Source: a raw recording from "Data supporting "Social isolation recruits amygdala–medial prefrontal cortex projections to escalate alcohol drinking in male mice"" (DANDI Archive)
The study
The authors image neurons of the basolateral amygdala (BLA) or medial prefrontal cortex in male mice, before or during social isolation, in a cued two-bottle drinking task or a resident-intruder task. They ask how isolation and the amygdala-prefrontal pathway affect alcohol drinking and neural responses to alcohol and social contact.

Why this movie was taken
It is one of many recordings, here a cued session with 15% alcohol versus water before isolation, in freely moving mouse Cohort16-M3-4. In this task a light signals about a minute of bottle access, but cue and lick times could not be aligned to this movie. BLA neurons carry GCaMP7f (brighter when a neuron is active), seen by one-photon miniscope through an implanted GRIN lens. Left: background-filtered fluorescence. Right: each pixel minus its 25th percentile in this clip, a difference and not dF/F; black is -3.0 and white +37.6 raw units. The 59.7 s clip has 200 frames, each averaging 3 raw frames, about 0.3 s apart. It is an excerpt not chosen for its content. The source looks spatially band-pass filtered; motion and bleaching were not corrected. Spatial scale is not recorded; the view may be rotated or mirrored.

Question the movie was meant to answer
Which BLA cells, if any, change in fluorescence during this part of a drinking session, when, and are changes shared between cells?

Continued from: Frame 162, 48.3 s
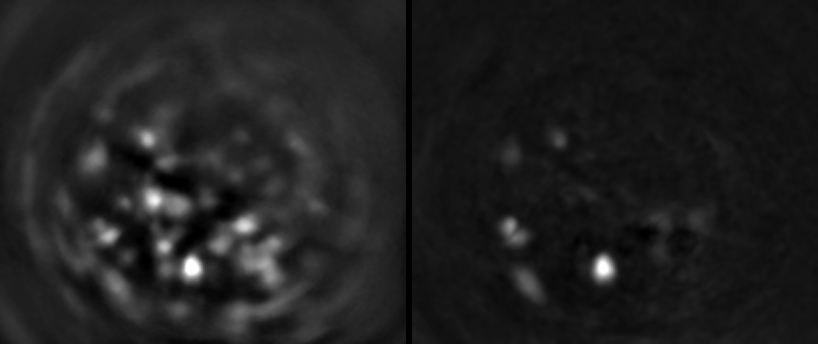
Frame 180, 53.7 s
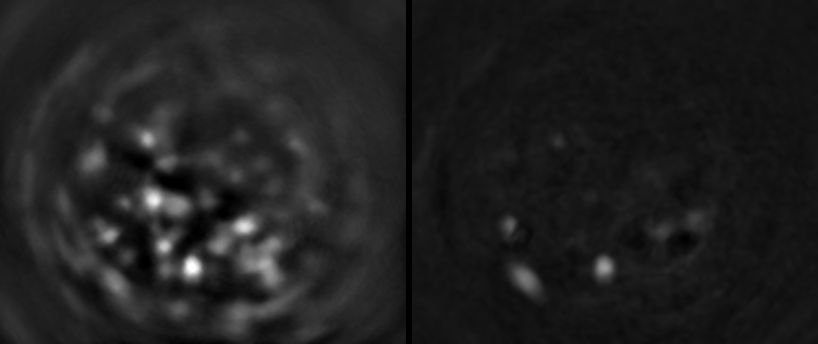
The BLA's active set is changing hands again: the lower-cluster neuron steadily clears calcium while an elongated marginal source becomes more active. The lower neuron dims throughout the interval but is still raised at 53.7 s. A decline spread over more than 5 s fits tapering spikes, or slow calcium clearance, better than an abrupt stop followed by fast GCaMP7f decay alone.

In the V-shaped pair, the second cell's rise is short-lived. It fades from its peak at 48.3 s and is close to its low level by 53.7 s, while its partner dims more slowly. This fits a brief burst in one cell beside longer-lasting activity in the other.

The elongated source dips slightly until 51.0 s, then brightens in small steps to about 53.4 s without shifting or changing shape. It has now stepped up several times, so it is probably a neuron stretched by GRIN-lens distortion near the margin. The formerly dominant neuron and the outer cell near it only go on declining smoothly, with no new burst. Dark patches at the first bright pair fluctuate by amounts that are tiny beside that pair's earlier rises, so slight tissue movement can account for them.

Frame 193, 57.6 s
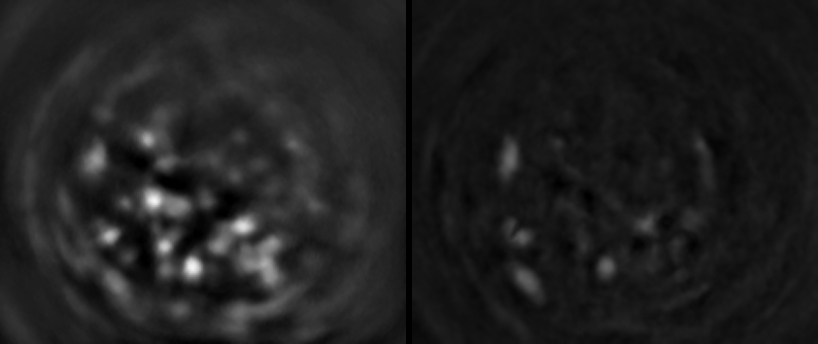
Two BLA neurons on the same margin become active in sequence while the others clear calcium. The second cell of the V-shaped pair, which had just faded, starts up again by 54.3 s, peaks near 54.9 s and then declines slowly, while its partner shows no matching surge. This fits a second short spike burst and again separates the two cells. Farther along that margin, the neuron that dominated near 34-35 s fires again: it is barely raised at 54.9 s, is strongly raised by 55.8 s and begins to fade after about 56.4 s. It brightens in place in the filtered view, so a fresh burst is probable; it is this cell's third of the clip. The staggered onsets could reflect delayed shared input, but independent firing fits too.

The elongated source and the lower-cluster neuron dim gradually, with no visible response to either burst. By 57.6 s an edge streak on the opposite side and faint texture across the field appear together, so tissue movement or refocusing probably explains the simultaneous reshaping of the dark patches at the first bright pair.

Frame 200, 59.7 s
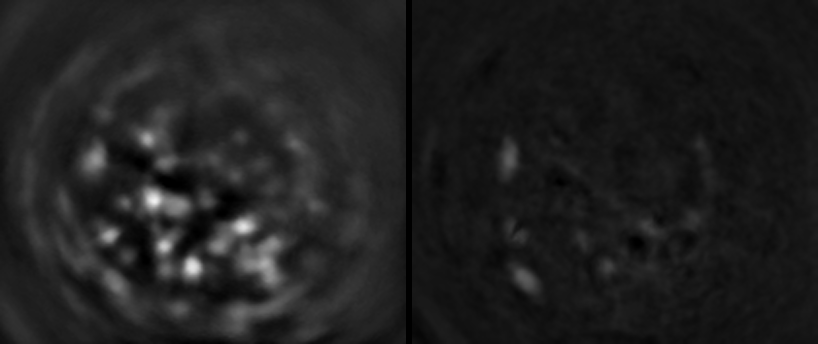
The clip ends in calcium clearance, with no new burst. The lower-cluster neuron, the strongest responder of the last 20 s, dims steadily until it is only weakly raised. The formerly dominant marginal neuron and the V-shaped pair also fade, while the elongated source barely declines, so it probably keeps spiking or clears calcium slowly.

At the first bright pair, two dark patches persist from 58.2 to 59.1 s although the edge streak and field texture have largely gone. The deeper one is only about 3 units below that cell's low reference, against a 44-unit rise earlier, so it is the floor of a finished decay or slight movement, not evidence of reduced firing. A faint spot beside the lower-cluster neuron is too weak to call active.

Over the minute, a small set of BLA neurons took turns in bursts, and many cells fired more than once. Most onsets were staggered, but at least seven sources rose within two frames near 21 s, and smaller groups did so near 27 and 29-31 s. That fits selective drive that is sometimes shared, but without cue or lick times it cannot be tied to drinking.

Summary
BLA principal neurons and local interneurons together keep firing sparse. When a neuron fires, calcium entry brightens GCaMP7f, and the signal falls as the cell clears calcium. Over this minute a small, changing set of neurons took turns, each with a rise of about 0.3-2 s and then a smooth decline of many seconds. Three somata were strongly raised at 0.0 s. A neighbouring pair joined at 0.6-0.9 s, marginal cells at 3.3 and 4.2 s, and one member of a bright pair at 5.4 s. One marginal lobe fired at 19.8 s, and at 20.7-21.0 s at least seven sources rose, the lower-cluster neuron most strongly. Further bursts came at 24.6-25.8 s, in both members of the bright pair at 27.3 s, and at 29.4-30.3 s. A marginal neuron dominated near 34-35 s. The neighbouring pair fired again, separately, at 37.5 and 43.5 s. A marginal lobe rose from 40.2 s and the lower-cluster neuron from 41.1 s, dominating until about 49 s. Marginal bursts followed at 47.7, 54.3 and 55 s, and the clip ended in calcium clearance.

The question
The movie answers it partly. Which cells change, and when, is fairly clear: the frames at 1.5, 21.0, 27.3, 33.9 and 42.6 s show compact somata brightening in place while other bright somata change little. Dark patches, as at 14.1 and 40.8 s, are mostly late decay in cells whose reference level is set high by long activity, not inhibition. Changes are sometimes shared: near 21 s, at least seven sources started within two frames, more than in any of 2,000 random time shifts of the sources' onsets, although some sources were picked because they changed then. Smaller groups started near 27 and 29-31 s. Most other onsets are staggered. Tissue movement was very small and explains some flicker, not these rises. Without cue or lick times, none can be tied to alcohol, water or drinking.

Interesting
1. Near 21 s the lower-cluster neuron, one marginal lobe, a cell on the opposite margin, a compact soma, an upper patch and others rise together, yet peak and decay at different rates, while the bright pair does not join. A common input may start a selected group, with each cell setting its own response length. Confidence is fairly high for the coincidence and low for its cause; test whether such events recur at cues or licks over the whole session, against time-shifted controls.

2. Partnerships between neighbours are not fixed. One pair starts within a frame at 0.6-0.9 s but fires separately at 37.5 and 43.5 s; the bright pair does the reverse, one cell alone at 5.4 s and both at 27.3 s. The two lobes of the marginal signal also fire both alone and together. Adjacent neurons probably receive partly different drive. Confidence is moderate; test with source separation and session-long pairwise correlations.

3. Each cell seems to have its own rate of decline. One cell falls to half in 3.6 s after both a large and a half-sized burst, another in about 10 s both times, and a third in 5.7 and 4.8 s. This points to cell-specific calcium clearance or indicator buffering as well as tapering spikes. Not every cell is this constant (one took 6.9 then 4.8 s). Confidence is low to moderate; test by driving single identified cells with fixed spike trains while recording spikes and GCaMP7f.

